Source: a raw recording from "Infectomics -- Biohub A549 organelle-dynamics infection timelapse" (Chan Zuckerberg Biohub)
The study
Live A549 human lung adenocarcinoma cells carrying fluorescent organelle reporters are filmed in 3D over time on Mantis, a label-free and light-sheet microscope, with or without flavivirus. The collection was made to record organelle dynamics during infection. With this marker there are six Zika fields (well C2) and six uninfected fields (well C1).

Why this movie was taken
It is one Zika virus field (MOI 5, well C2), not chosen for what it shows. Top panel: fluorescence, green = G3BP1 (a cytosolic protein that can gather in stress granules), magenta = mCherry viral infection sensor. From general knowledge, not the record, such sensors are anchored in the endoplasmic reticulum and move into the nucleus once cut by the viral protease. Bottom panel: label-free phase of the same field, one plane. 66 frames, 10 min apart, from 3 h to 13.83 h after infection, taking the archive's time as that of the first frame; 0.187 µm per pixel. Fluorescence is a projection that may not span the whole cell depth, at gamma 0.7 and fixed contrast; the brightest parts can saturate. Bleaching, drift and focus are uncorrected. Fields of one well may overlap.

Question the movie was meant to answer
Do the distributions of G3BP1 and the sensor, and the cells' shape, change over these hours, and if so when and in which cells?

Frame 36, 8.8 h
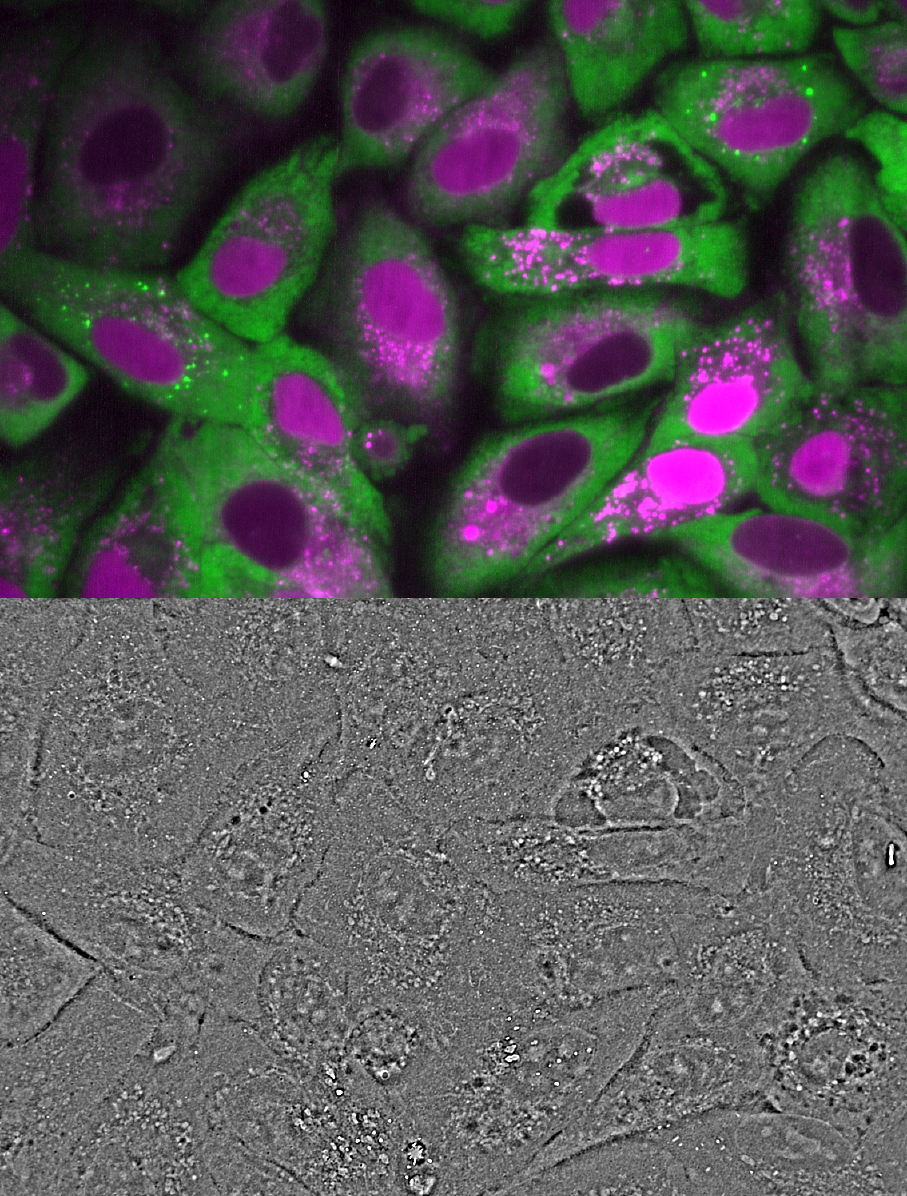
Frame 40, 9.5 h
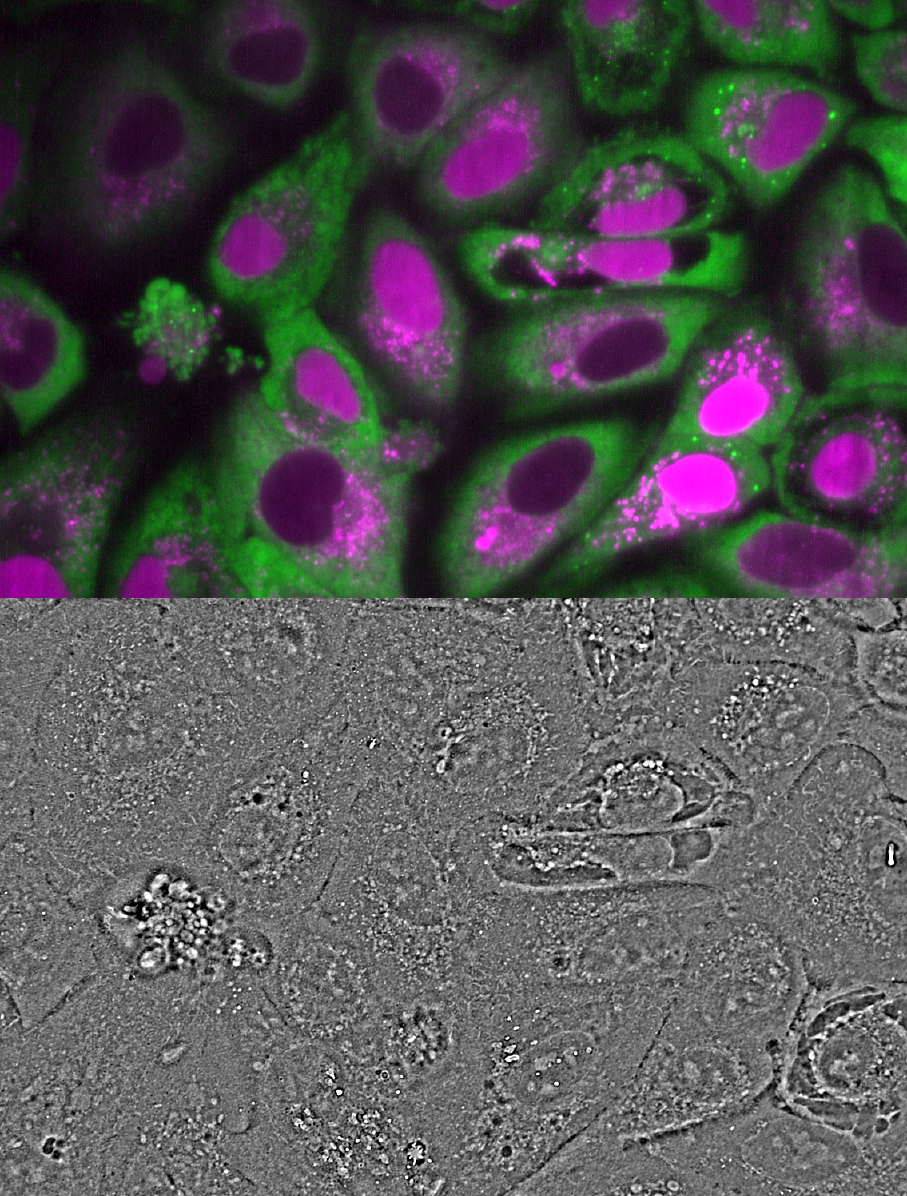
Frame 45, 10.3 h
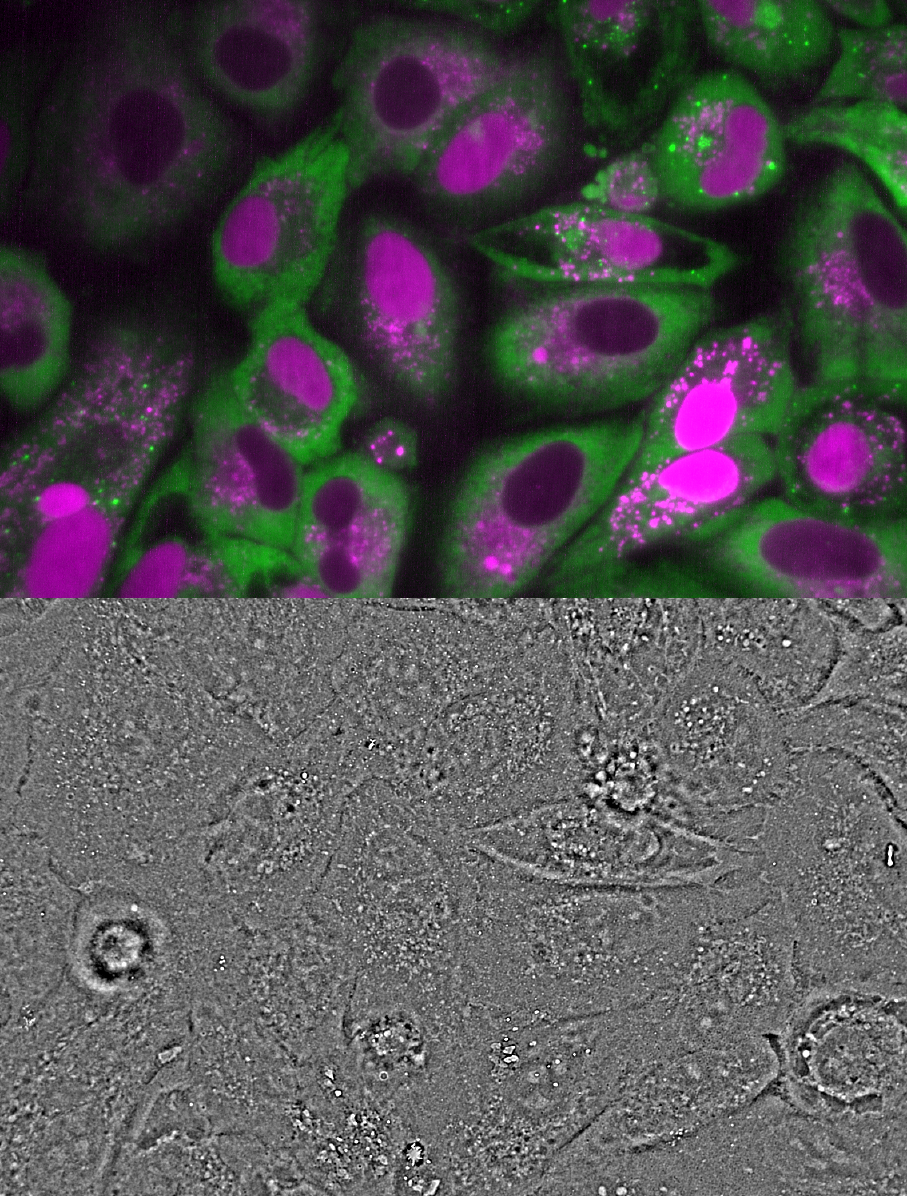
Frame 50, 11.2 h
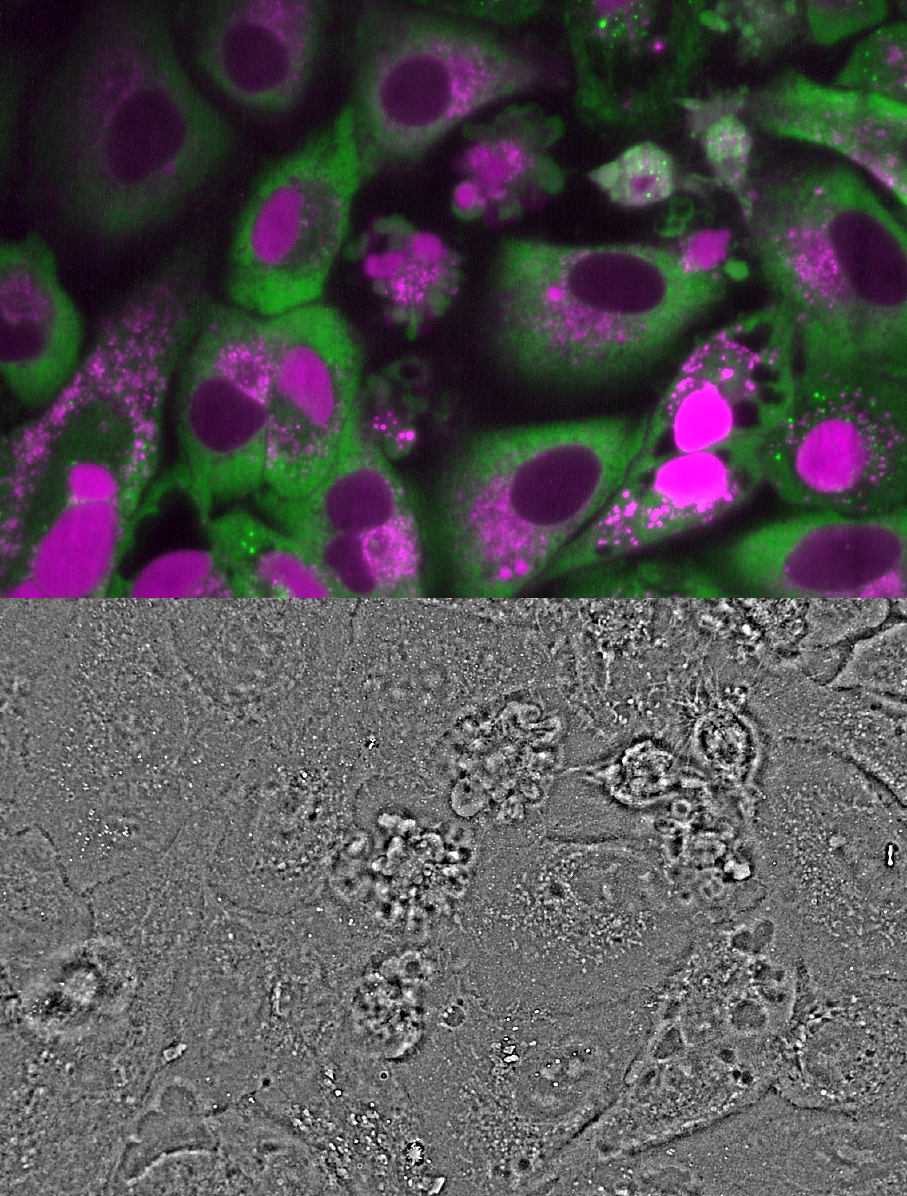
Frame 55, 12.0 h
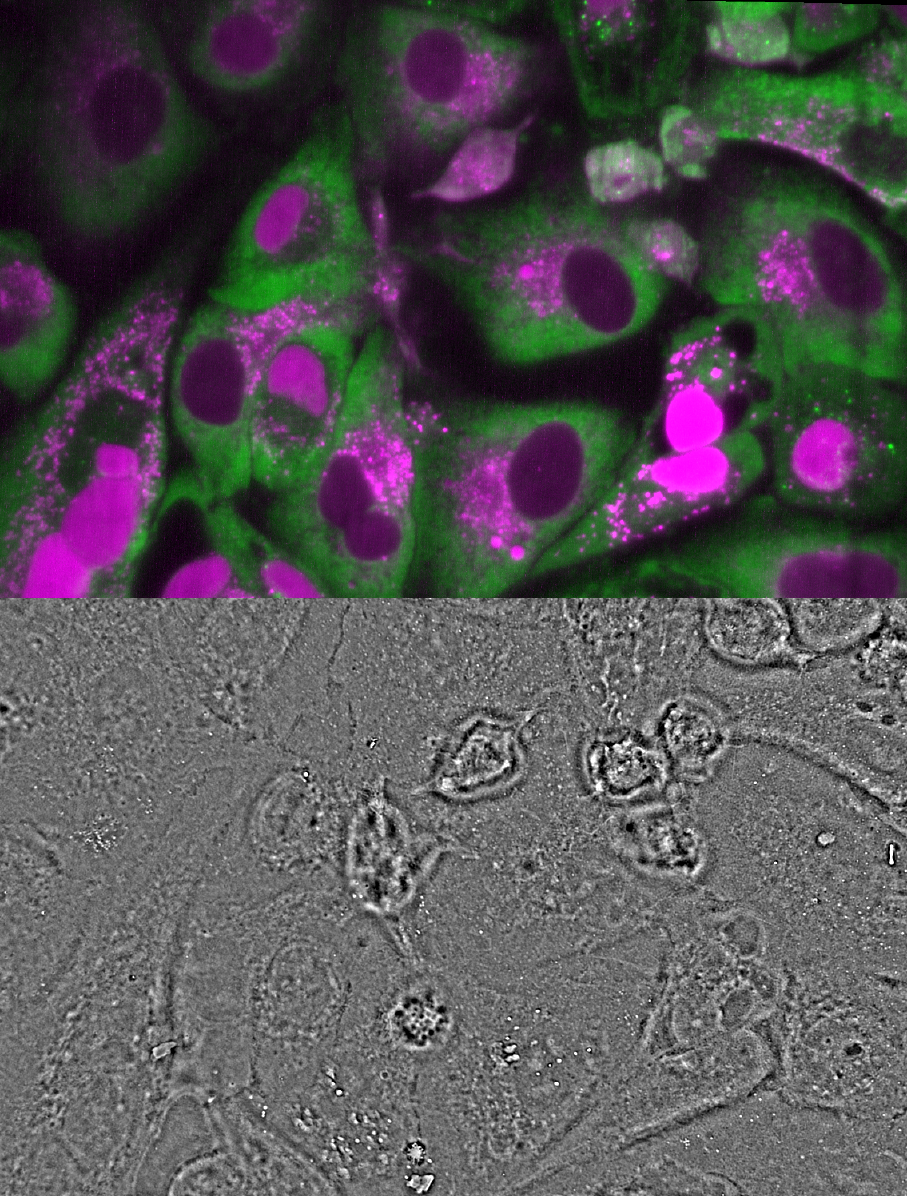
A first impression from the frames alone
A vacuolated cell clears its large spaces, lives on for hours, then dies without swelling again. Frames show phase-dark vacuoles becoming crescent spaces around the nucleus (8.2-10.2 h), their recession with a few G3BP1 foci by about 11 h, a spread cell at 12.5 h and blebs at 12.7 h. Other work treats Zika ER vacuolation as leading to paraptosis-like death (PMC6971992). Here swelling looks reversible and separable from the final, apoptosis-like death. Inference: the cell restored ER or endosomal volume control and later crossed a different death threshold.

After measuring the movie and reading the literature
Some Zika-exposed cells lose big vacuoles before dying
In Zika-exposed cultures, 6 of 12 hand-followed cells with large empty-looking spaces lost them while still alive; three of those six later died by blebbing, two stayed alive and clear, and one swelled again.

What cannot be tested comes first: no full-depth stack and no marker of ER, endosomes, caspases or ER stress is available here. The compartment, the cause of its clearing and the kind of death remain unknown.

Zika infection fills cells with large vacuoles, usually described as leading to a paraptosis-like death. The first reader proposed that one cell emptied these spaces, lived on and died without swelling again.

The observation holds. The right-edge cell, with sensor already in its nucleus, gains many dark spaces at 8.8 h. By 9.2-10.2 h they are crescents between nucleus and rim, dark in phase and excluding G3BP1. They collapse from 10.3 h and are essentially gone by about 11 h. Local G3BP1 falls from 220 to 52 and returns to 193; phase contrast rises from 15.5 to 25.7 and falls to 17.7. The cell is spread at 12.5 h and blebbing ten minutes later. Numerous G3BP1 foci appear as the spaces collapse. Small vacuoles and slits are visible before death.

Some measures speak against or fail. A whole-ring void score is as high before the spaces as at their peak, and the sector score dips again at 12.2 h, probably at the cell border.

The event repeats but is not the rule. Of twelve vacuolated cells followed by eye in four infected fields, six cleared and six did not. Three of the six clearers died later without large spaces, two stayed alive and clear, and one swelled again at about 13 h. Two cells of the main upper pair died with spaces present. Two control fields showed no large crescents in selected frames, but automated counts did not separate infected from control. All infected fields share one well.

Could the image handling create this? A projection that omits part of the cell and a single phase plane could hide spaces that move up or down. This is unlikely as the full account: a neighbour shows sharp spaces in the same frames, and G3BP1 refills the zone. Height change inside the cell is not excluded.

The foci burst at collapse is seen in one of six clearers; elsewhere foci start near the onset of spaces or hardly appear. Nuclear re-expansion occurred in two of three cells measured. Neither is a general feature.

Reversible virus-linked vacuoles are published for BK polyomavirus. The Zika papers opened describe vacuoles and death, not clearing; the primary time-lapse study could not be read. What may be new is clearing in living Zika-exposed cells, a new case of a known kind.

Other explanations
1. Focus, depth, drift or projection: spaces moved outside the imaged slab as the cell flattened. For: projection may not span the cell, phase is one plane, frame-to-frame shifts reach about 9 px, green sharpness varies 3.1-4.4. Against: same-frame sister control, refilling, six cells at different times. The sister control does not exclude a height change inside the target. About 0.12.
2. Extracellular cleft or overlapping neighbour: crescents are peripheral and the cell is cut by the image edge. Against: perinuclear vacuoles precede them, septa cross them, a G3BP1 rim lies outside. About 0.07.
3. Macropinosome or endolysosome swelling rather than ER: cannot be separated; about even.
4. Clearing is a step in dying, not recovery. For: G3BP1 stays low (ring median 69 at f34, 61 at f48, 54 at f58, bleaching uncorrected), foci persist, 3 of 6 clearers die. Against: 2 of 6 still alive and clear at the end. About 0.4.
5. Phototoxicity or medium effect: not excluded; absent in two similarly filmed controls; about 0.05.

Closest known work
Nearest opened: PMC6971992, review: time-lapse and electron microscopy of extensive ER-derived vacuoles in Zika-infected cells ending in paraptosis-like death; ZVAD only slightly rescued survival and did not affect vacuoles. Same: virus, vacuoles, death. Left as new: clearing in living cells before death, which the passages read do not describe.
PMC11581322 (opened): BK polyomavirus, high dose, transient vacuoles that disappear 'apparently without harming the cells'. Same: virus-linked vacuoles that reverse. Differs: virus, cell, endolysosomal, entry-related, many hours.
PMC5470047 (Monel 2017, primary time-lapse study): attempted, not in the open collection, unread; it could already show clearing.
PMC9555206 (opened): Zika vacuoles in neural progenitors, reduced by heparin; no spontaneous clearing in passages read.
PMC7508361 (opened): vacuolated Zika-infected myoblasts, caspase-independent; no clearing in passages read.
PMC6613768 (not opened, abstract): Zika disrupts arsenite-induced stress granules; no link to vacuoles there.

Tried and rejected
First nuclear track followed the wrong cell, discarded. All-round void fraction failed: border-contaminated and high before spaces appeared. Sister nuclear tracks merged or swapped; their sequence rests on images. Whole-field hole and focus counts did not separate infected from control: 20-54 holes in infected, 21-50 in controls; it also misses visible cases, so it is uninformative, and absence in controls rests on unblinded viewing of selected frames, f32-64. One control has small dark perinuclear vacuoles in a few cells, so small vacuoles are not infection-specific. Nuclear re-expansion tested in 3 clearers: target 112 to 129 um2, C_2_002002 upper-right about 100 to 140 (never back to 210-230), C_2_000002 cell NOT (185 to 133-160 and stayed near 150); dropped as a general claim. Focus detector in C_2_000002 (about 20-40 throughout) and C_2_002002 did not show a rise at clearing.

